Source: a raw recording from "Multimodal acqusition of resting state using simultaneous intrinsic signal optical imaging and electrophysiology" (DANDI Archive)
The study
Sensorimotor cortex of two anesthetized squirrel monkeys was recorded at rest over 35 sessions, with intrinsic signal optical imaging and a 32-channel linear electrode array running together, so that spontaneous blood-related fluctuations can be compared with local neural activity.

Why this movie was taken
It is one session of that collection, not chosen for what it shows. Adult male monkey W (6 years), array in motor/premotor cortex, no stimulus, no dye. Left: still reference photo of the surface vessels, repeated in every frame. Right: change in reflected 630 nm light; mid-gray is no change, darker usually means more deoxygenated hemoglobin, brighter less. This is a slow, indirect sign of activity and does not resolve cells. Harsh black-and-white speckle is likely glare, the electrode or noise. Imaged at 2 Hz; raw frames 563-882 of 1810, averaged in pairs: 160 frames, about 1 s each, 0-159 s of the clip. The authors' processed dR/R, apparently filtered to slow fluctuations, is lightly smoothed and shown at fixed contrast, -0.04% to +0.04%. No motion correction was added. Scale and orientation are not recorded; the electrical recording is not shown.

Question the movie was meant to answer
Does reflectance of the cortical surface change spontaneously at rest, and if so where, when and in what spatial pattern?

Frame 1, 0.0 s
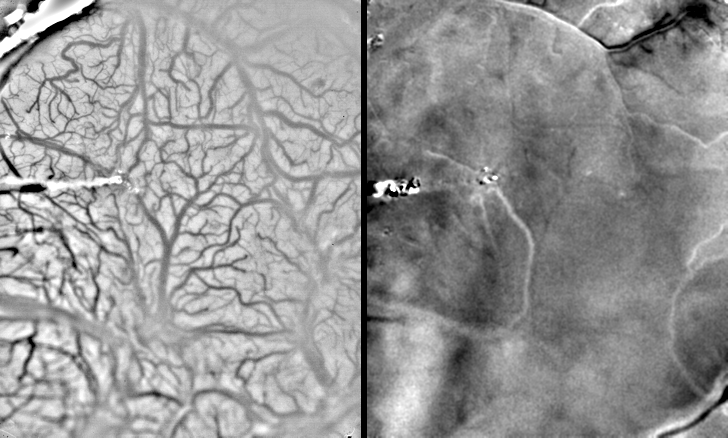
This is the living surface of squirrel monkey motor and premotor cortex, where neurons, astrocytes and capillaries lie beneath a net of pial arteries and veins. Pial arteries feed arterioles that dive into the cortex, and venules carry blood back up to the surface veins. Active neurons consume oxygen and, with astrocytes and interneurons, signal arteriolar smooth muscle to relax; the extra inflow normally outpaces consumption and washes out deoxyhemoglobin, which absorbs strongly at 630 nm. Arterioles also oscillate on their own (vasomotion), so a resting fluctuation need not be neural. With no stimulus, the recording asks whether this balance drifts spontaneously, and where.

At this moment the cortex is already uneven. A vessel running from the electrode tip is brighter than baseline, suggesting less deoxyhemoglobin or less blood in it; its path roughly follows a dark trunk in the reference photo, so it is probably a draining vein, though an artery alongside is possible. Tissue beyond the broad vessel below the electrode is split into a bright patch beside a darker band, while much of the remaining cortex sits near baseline. Paired light and dark edges on the large corner vessels could partly reflect slight brain movement. One frame cannot show whether these differences are rising or falling.

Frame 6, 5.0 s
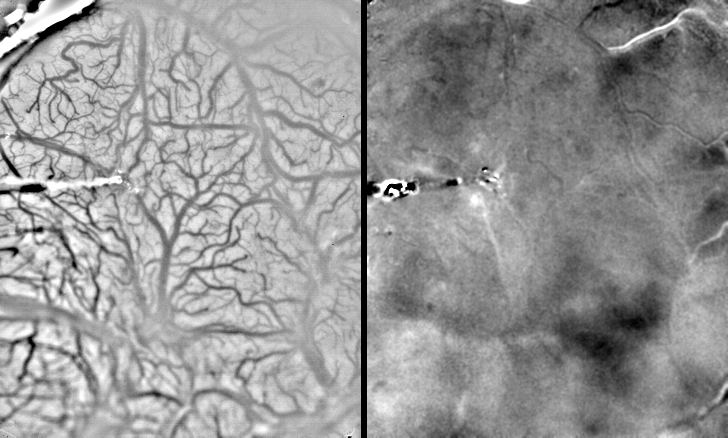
The resting cortex is changing its blood oxygenation or volume within seconds, and different territories change in different directions. The vessel from the electrode tip stops standing out by 5 s, but mainly because the cortex around it brightens to match. The vessel itself stays brighter than its own average, so its deoxyhemoglobin or blood content remains low while the neighbouring capillary bed catches up. The straighter vessel beside it, pale in the reference photo and possibly an artery, brightens from about 3 s and becomes traceable farther along its course.

Meanwhile tissue beside the base of the branching trunk darkens from about 1–2 s and keeps deepening and spreading. Its diffuse border suggests a change in the capillary bed: reduced arteriolar inflow, oxygen use outpacing supply, or more blood volume. Across the broad vessel, the bright patch and its dark neighbour both fade. The field's average hardly changes, as if a shared shift, such as one from blood pressure, had been removed in processing; some cortex must then look dark when other cortex looks bright, so opposite signs alone do not show opposite physiology. What remains is where and when each territory departs from the rest. Vasomotion or local neural activity could cause that, though the slow filtering limits what timing can tell us. The upper corner vessel flips from dark to bright, which could include movement.

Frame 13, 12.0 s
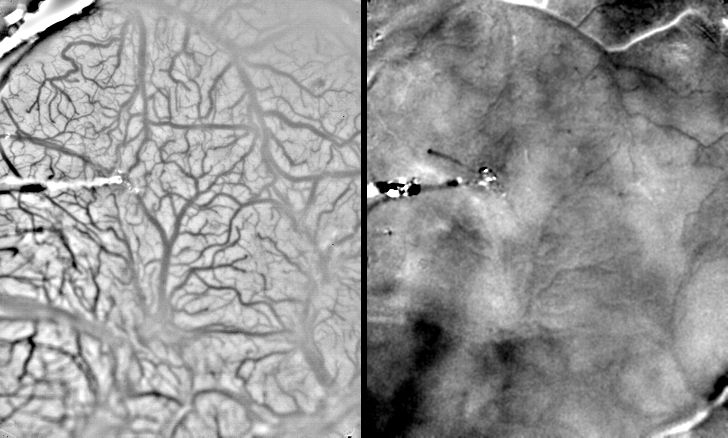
The deoxygenated or blood-rich territory gives way to others within seconds. The dark patch beside the base of the branching trunk fades from about 7 s and is nearly gone by 12 s. Tissue below the trunk base darkens from about 6 s, then cortex farther along the broad vessel, bright at 5 s, swings to strongly dark by 10–12 s. This resembles a wave, but the patches rise and fall largely in place, so neighbouring arteriolar territories oscillating out of phase could explain it as well as spreading activity.

Cortex around the trunk brightens, probably as fresh inflow dilutes deoxyhemoglobin, while the trunk's side branches emerge as dark lines. Those branches are probably veins, but the lines are mostly relief-like, with a light edge beside the dark one, and the whole vessel pattern shifts slightly over these seconds. Movement therefore probably draws much of them, and deoxygenated blood from tissue that was dark earlier, or venous filling, adds less. The straight vessel peaks near 7–8 s and then dims into its brightening surroundings; that alone does not show whether it is an artery.

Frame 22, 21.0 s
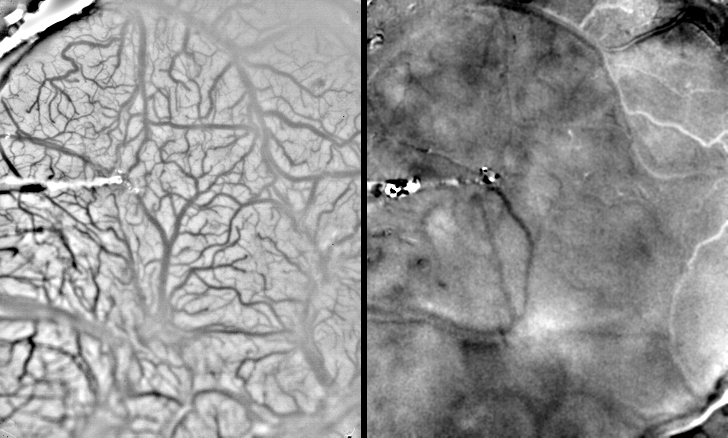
The contrast moves out of the tissue and into vessels: capillary-bed differences even out while connected surface vessels change together. The strongly dark cortex beyond the broad vessel recovers mostly between 16 and 20 s, and the diffuse dark patch below the electrode fades. From about 14–16 s the vessel from the electrode tip, bright at the start, darkens down the trunk to its base. The straight vessel follows by 20 s and the broad vessel develops a dark streak. Apart from the small patch below the electrode, cortex around and between the trunk and straight vessel was bright over the preceding seconds, so drainage from dark neighbouring tissue does not readily explain this. Venous filling could, and the vessel pattern shifts as the lines sharpen, so movement probably contributes. Because the straight vessel converges on the same junction and follows the trunk's swing, it now looks more like a vein than an artery.

The trunk's side branches fade, so its tributaries are not changing in unison. Across the field, vessels and the upper-corner tissue turn bright by 20–21 s, suggesting lower deoxyhemoglobin there. Cortex beside the trunk base also brightens, while cortex above the electrode darkens in patches, so the changes remain local in pattern.

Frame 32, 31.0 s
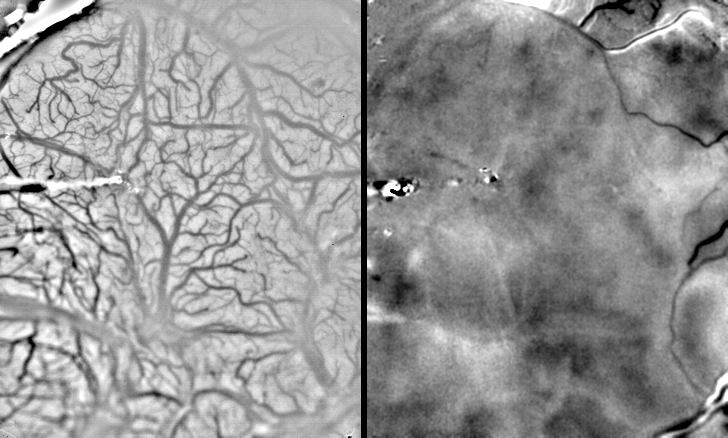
The neighbouring territories on either side of the broad vessel swing in opposite directions and then swap, near its junction with the trunk. Cortex beside the trunk base brightens to a peak near 24 s while tissue across the broad vessel deepens until about 25 s. Both return to baseline by about 29 s, and by 31 s their signs have reversed, with dark patches replacing the bright one. Local inflow waxing and waning, perhaps vasomotion, could do this. However, the vessel pattern across the cortex shifts slightly over the same seconds, so brain movement probably contributes, and the slow filtering can exaggerate such rebounds.

The trunk and straight vessel lose their excess deoxyhemoglobin or blood volume several seconds after the nearby cortex peaks. The trunk clears near its base first and last beside the electrode. A single bolus washing down from the tip would not do that; tributaries joining near the base, probably bringing better-oxygenated blood, could.

The far-side vessels flip from bright to dark from about 26 s, followed by upper-corner tissue, so regional drainage runs on different schedules. Movement may contribute along the paired-edged vessels.

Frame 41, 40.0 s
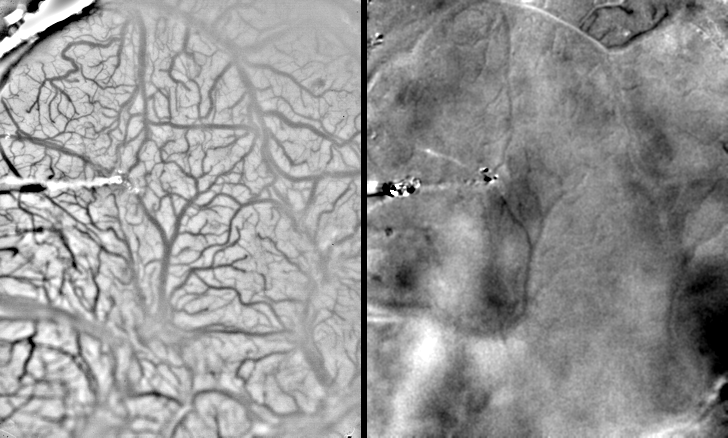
Tissue and trunk darken in overlapping phases, which only partly fits tissue first and vein second. Cortex around and below the trunk base, away from the electrode, darkens to a maximum near 34 s, then fades through 38 s, while tissue just across the broad vessel is brightest near 35–36 s. As that cortex fades, the strip between the straight vessel and trunk darkens, most strongly at 40 s. The trunk begins to darken along its middle and base by 38 s, while its segment beside the electrode is still faintly bright against its surroundings, and by 40 s it is dark throughout. Deoxyhemoglobin from the first patch may be reaching the vein, but the trunk darkens together with the strip beside it, so shared venous filling fits as well. The vessel pattern also shifts toward 40 s, so movement probably sharpens the trunk's outline. The near-tip segment again switches last, so tributaries joining lower down probably set the trunk's timing.

A compact territory just beyond the electrode tip darkens from 32 s and persists, so local supply and consumption recover there on a separate schedule. At the far edge, tissue enclosed by a curved vessel darkens progressively and most strongly at 40 s, perhaps reflecting a separate arteriolar supply.

The upper-corner tissue swings from dark to bright, while paired-edged vessels there fade abruptly between 38 and 40 s, where movement may contribute.

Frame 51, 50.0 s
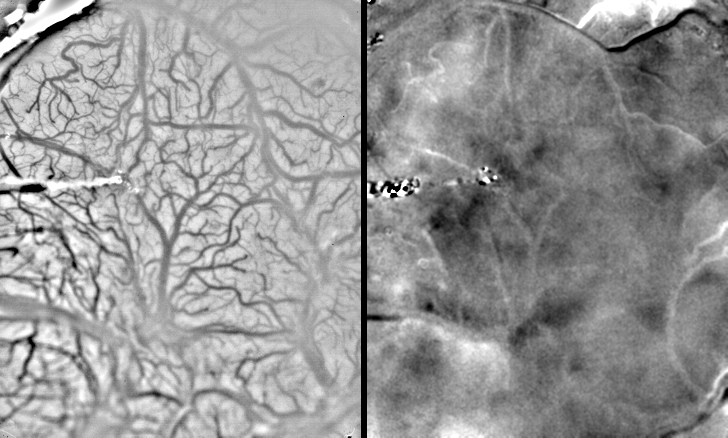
The trunk and broad vessel take on the deoxygenated or blood-rich signal together. At 42–43 s a continuous dark line runs from the trunk through its base into the broad vessel, and its parts are darkest within a few seconds of one another in no consistent downstream order. The trunk fades by 45–47 s, leaving a short remnant at its base and a dark stretch along the broad vessel. The shared line fits veins joined in one outflow path, but the frames do not show a front passing along it, so venous filling or slight movement could also produce it.

The strip between the straight vessel and trunk clears over the same seconds, but by 50 s cortex just below the electrode deepens and a new dark patch appears on the other side of the trunk base. The strongly dark far-edge territory recovers mostly between 45 and 50 s.

By 50 s the trunk's branches, the straight vessel and many distant vessels are bright together. At 20–21 s distant vessels were also bright, but the trunk and straight vessel were dark, so these vessel groups are not locked together. Perhaps a shared change in vascular tone or blood oxygenation adds to the local swings. Bright vessels crossing darkened tissue could also be narrowed arteries, so the straight vessel's identity stays open.

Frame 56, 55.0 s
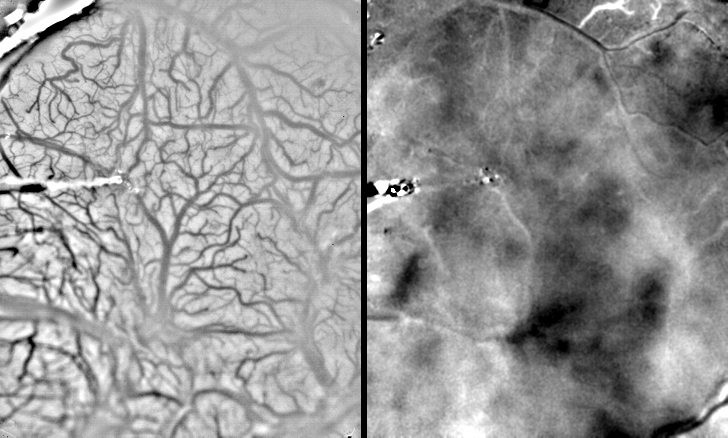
The cortex drained by the branching trunk is entering another deoxygenated or blood-rich phase, this time mainly on the side away from the electrode. The patch beside the trunk base deepens from 50 to about 53–54 s and eases slightly by 55 s, while a second patch near the far-edge vessel darkens in place and fainter darkening fills in between and above them. Separate centres growing together fit several arteriolar territories losing inflow or outpacing their supply better than one spreading front.

The cortex just below the electrode meanwhile recovers, and a small territory beyond the straight vessel darkens from 53 s. The trunk and its near-tip segment remain bright beside darkened tissue, as expected if venous blood lags the capillary bed, though the trunk has not yet darkened.

At the far edge the curved vessel is bright first, then tissue on both flanks brightens from 52 s. That order is opposite to drainage and could reflect arterial supply, but its identity is uncertain. Upper-corner tissue darkens independently.

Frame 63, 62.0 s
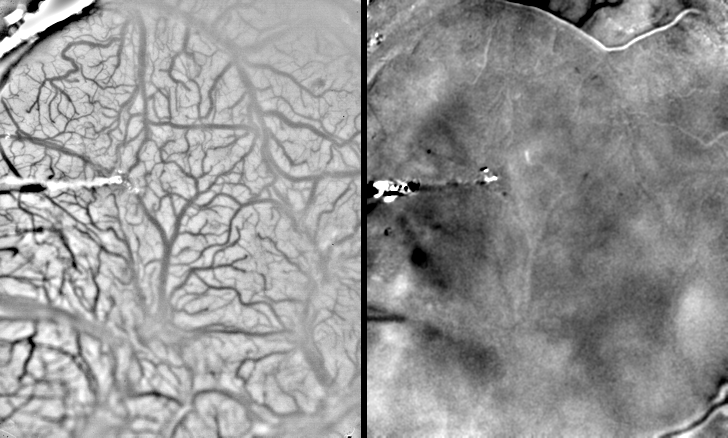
The deoxygenated or blood-rich phase ends without the trunk following, which argues against a fixed tissue-then-trunk sequence. The patch beside the trunk base clears quickly from 55 to 58 s, leaving thin dark lines at the junction that linger and fade by 60–61 s. These are probably side veins carrying the last deoxyhemoglobin from that patch into the broad vessel, bypassing most of the trunk. The trunk stays slightly bright and is only drifting toward baseline at 62 s, some 8 s after the tissue peaked.

The other two centres recover later: each has lost only somewhat more than half of its darkening by 62 s, and the upper one deepens until 57–58 s first, consistent with separately regulated arteriolar territories.

Darkening now builds on the electrode side: diffusely between electrode and trunk, and across the broad vessel from 58 s. The compact patch beyond the straight vessel shrinks to a dark spot. The upper-corner vessel flips to bright by 60–61 s, possibly partly through movement.

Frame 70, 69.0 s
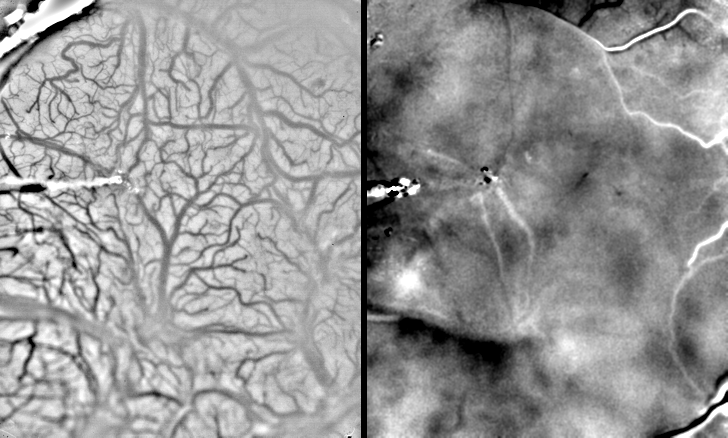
The surface vessels now carry less deoxyhemoglobin or less blood, even where the tissue beside them is dark. The trunk's near-tip segment and the straight vessel brighten sharply between 64 and 66 s, followed by fine tributaries at the trunk base, while a pocket of cortex between them darkens until about 66–67 s and eases by 69 s. Better-oxygenated venous outflow or shared vessel narrowing could do this. A long vessel above the electrode darkens instead, so the change is not uniform.

At the far edge, enclosed tissue is bright at 62–63 s, the curved vessel brightens from 64 s, and the tissue along its inner side then turns dark by 68–69 s. This tissue-first order fits drainage, weakening my earlier hint that the vessel was arterial.

Diffuse darkening below the electrode breaks up as a neighbouring patch brightens from 63 s, whereas cortex across the broad vessel darkens strongly to a maximum at 68–69 s. Its sharp border and the broad vessel's paired edges suggest some movement, but the vessel pattern as a whole shifts little over these seconds, so the diffuse darkening probably reflects a local blood change.

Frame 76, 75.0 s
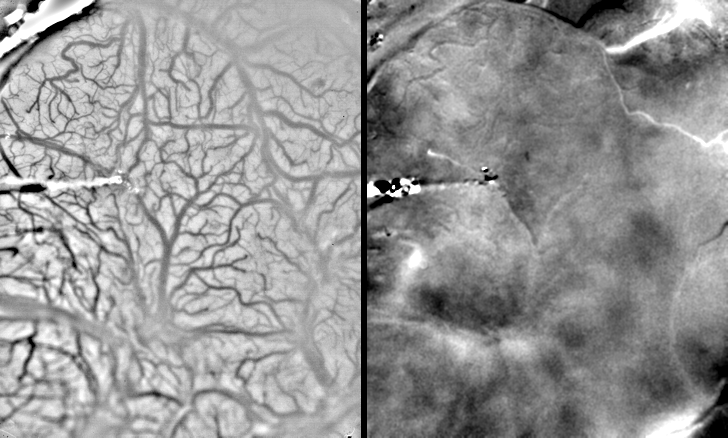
The cortex on either side of the broad vessel swaps phase again, as it did near 26–31 s. The deoxygenated or blood-rich tissue across that vessel recovers from 71 to 74 s and is bright alongside the vessel by 75 s, while cortex on the electrode side darkens from about 71 s and most strongly by 75 s. At 71–72 s the darkness spans both sides, so spread is possible, but two neighbouring arteriolar territories oscillating out of phase fit as well. The vessel pattern across the cortex shifts over the same seconds, so movement probably contributes to the swap, especially to the bright rim along the vessel, although the earlier darkening across it was strong while the brain was nearly still.

The straight vessel loses its brightness by 72–73 s, about 5 s after the pocket beside it was darkest, and the trunk dims but stays faintly brighter than its darkening surroundings. Delayed drainage could explain this, as could a shared vessel narrowing that relaxes. A thin dark edge then appears on the near-tip trunk segment while fine vessels above the electrode gain relief-like outlines, which fits slight brain movement.

A round territory between trunk and far edge stays dark throughout, on its own schedule.

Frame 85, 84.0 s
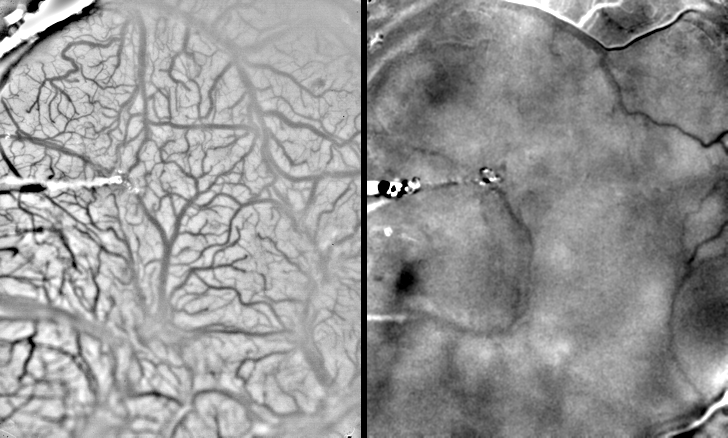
Tissue darkens before the trunk here, so that order can occur, but the trunk's failure to follow near 62 s shows it is not fixed. Deoxygenated or blood-rich cortex on the electrode side of the broad vessel is darkest near 77 s and fades from 78 s, while the wedge between the straight vessel and trunk darkens at their base, strongest around 77–81 s. Both vessels stay slightly bright beside it. As the wedge clears, the trunk turns dark between 82 and 84 s, from electrode tip to base and into the broad vessel. Delayed deoxyhemoglobin from these capillary beds may contribute, although the nearly simultaneous darkening along the trunk also fits venous filling.

The round territory beyond the trunk recovers by about 80 s. At the far edge, the curved vessel darkens from 78 s, upper part first, before the tissue enclosed by its middle darkens at 82–84 s. It may be draining other cortex, including the lower corner that was dark earlier, or be arterial; its identity stays open. A compact spot below the electrode also darkens from about 80 s. Upper-corner vessels flip sign, possibly partly through movement.

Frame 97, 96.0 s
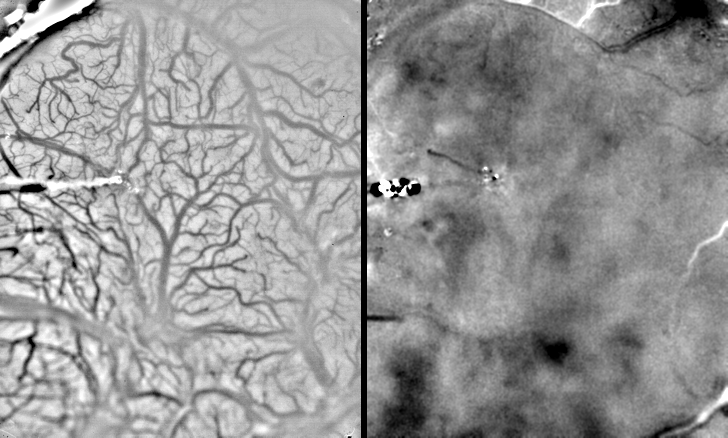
The cortex upstream of the trunk is already better oxygenated or less blood-filled while the trunk still carries the opposite signal. Tissue below the electrode brightens from about 86 to 90 s beside a trunk that is darkest near 86–88 s, supporting delayed venous outflow. The trunk then fades by 92 s, again clearing near its base before its upper stretch, as better-oxygenated tributaries joining lower down would produce.

At the far edge, the enclosed tissue and curved vessel darken together until about 86–88 s and recover by 92 s. A connected branch turns bright by 94 s, perhaps carrying better-oxygenated blood, although arterial narrowing could look similar.

A new deoxygenated or blood-rich phase builds along and across the broad vessel from 88–90 s. By 94 s it includes a compact dark centre beyond the trunk base, where cortex was bright at 86 s, and separate patches nearby. This reversal in place favours local arteriolar control, though spread remains possible. The recently bright tissue below the electrode also darkens, and a short vessel reaching the tip darkens from 92 s.

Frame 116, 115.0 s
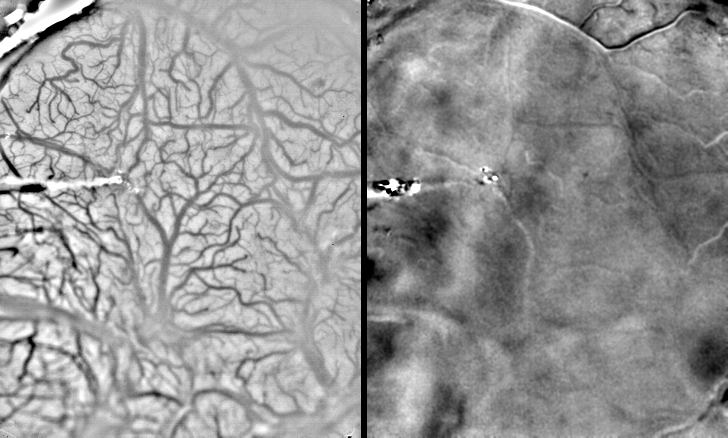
The dark centres behave as fixed local territories that switch on again, even though the deoxygenated or blood-rich phase first seems to travel. From 96 to 102 s darkness shifts from the compact centre beyond the trunk base toward the far edge, but after that front fades, the original centre and its neighbour darken again in place by 109 s, about 13 s after their earlier appearance. This favours recurrent arteriolar tone, perhaps vasomotion, although slow filtering can shape such rhythms. The far-edge lower corner swings from bright at 102–106 s to dark by 112 s.

Tissue around the electrode tip darkens by 99–102 s, and the trunk then darkens from the tip toward its base by 106 s, unlike earlier base-first clearing. Upstream tissue probably feeds the vein this time. The straight vessel darkens too but clears after the trunk, supporting a separate vein. The broad vessel is bright at 106 s while the trunk is dark, so trunk outflow alone does not set its signal. By 115 s the trunk is bright beside newly dark tissue.

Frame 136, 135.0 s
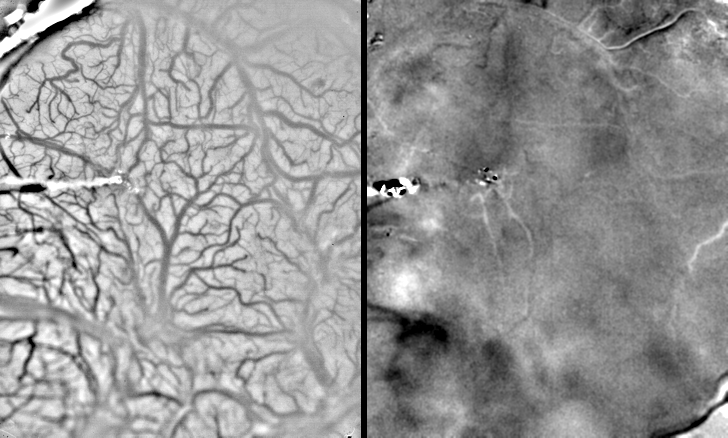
The cortex on either side of the broad vessel swaps phase again, much as near 26–31 and 70–75 s. These neighbouring territories may have recurrent, separately timed arteriolar inflow, but the vessel pattern across the cortex again shifts in step with the swap, so movement probably contributes. On the electrode side, a deoxygenated or blood-rich patch contracts to a compact core by 125 s and persists to 128 s while tissue across the vessel is mostly bright. By 132 s the signs are reversing, and by 135 s they contrast strongly. The vessel's sharp dark edge looks partly like movement; the diffuse tissue change extends well beyond it, but recurs with the shift and so cannot be separated from it here.

The wedge beside the trunk is dark at 115–118 s and bright by 128 s. The trunk becomes only faintly dark toward its base at 132 s, then it and the straight vessel brighten by 135 s, consistent with delayed, better-oxygenated outflow, though shared narrowing remains possible. The straight vessel stands out more than the trunk at 125 s, so their signals are not fully coupled.

The far-edge lower corner recovers by 125 s as patches nearer the trunk darken; spread or separate local timing could explain this.

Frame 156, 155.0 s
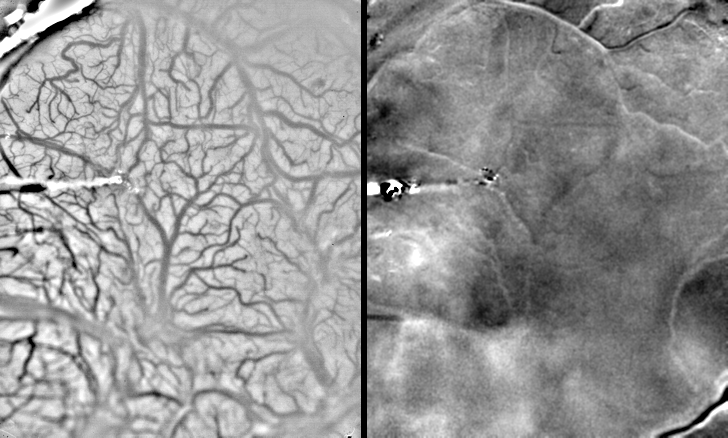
The deoxygenated or blood-rich phase passes from cortex across the broad vessel, through a compact centre below the trunk base at 145 s, to patches flanking the base by 152–155 s. Tissue across the vessel brightens meanwhile, so the two sides swap phase again. This looks more like travel than the earlier swaps, but the compact centre darkens and fades largely in place, so staggered arteriolar inflow remains as plausible as spread. The vessel pattern also shifts between about 145 and 153 s, so movement may add to the swap.

The trunk and straight vessel brighten along their lengths by 138 s, and the broad vessel follows by 142 s, probably as better-oxygenated blood drains into it. The trunk's base fades first while its near-tip segment stays bright, and one side branch darkens by 152 s, again suggesting separately timed tributaries.

At the far edge, the curved vessel is dark around bright tissue at 142 s, then bright around dark tissue by 152 s. Delayed drainage could produce this opposition, but so could an artery dilating and then narrowing.

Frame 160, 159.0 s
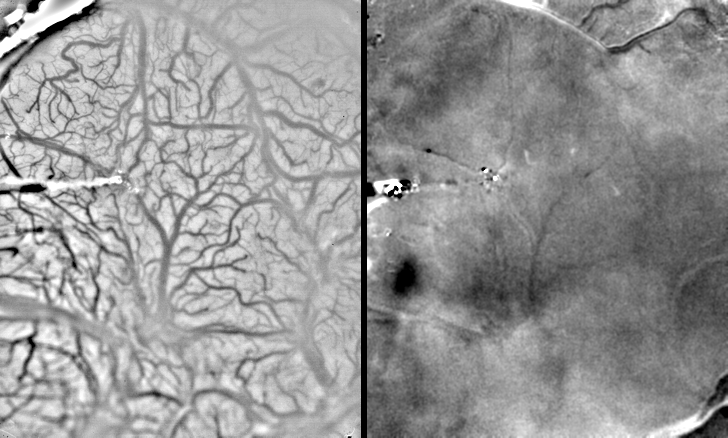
The trunk again takes on the deoxygenated or blood-rich signal, while only one of the two patches beside it clears. The patch on the far side of its base fades from about 153 s and is at baseline by 159 s; the patch on the electrode side stays dark to the end. A dark line emerges in the trunk by 157 s and sharpens through 159 s, continuous with the branch on the side away from the electrode. The near-tip segment stays faintly bright, so that other tributary probably supplies the deoxyhemoglobin, perhaps from the patch that has cleared, although venous filling remains possible.

Below the electrode, a compact focus beside the brightest tissue at 155 s turns dark by 157 s and intensifies to 159 s. Such a confined reversal suggests a small arteriolar territory losing inflow or outpacing its supply; nothing here identifies a neural trigger. Enclosed far-edge tissue recovers as cortex above the electrode darkens in a band. Corner vessels reverse their paired edges, probably partly through movement.

The resting cortex thus fluctuates throughout the clip as recurring, separately timed territories. Surface veins fluctuate too, but without a steady delay after the tissue beside them.

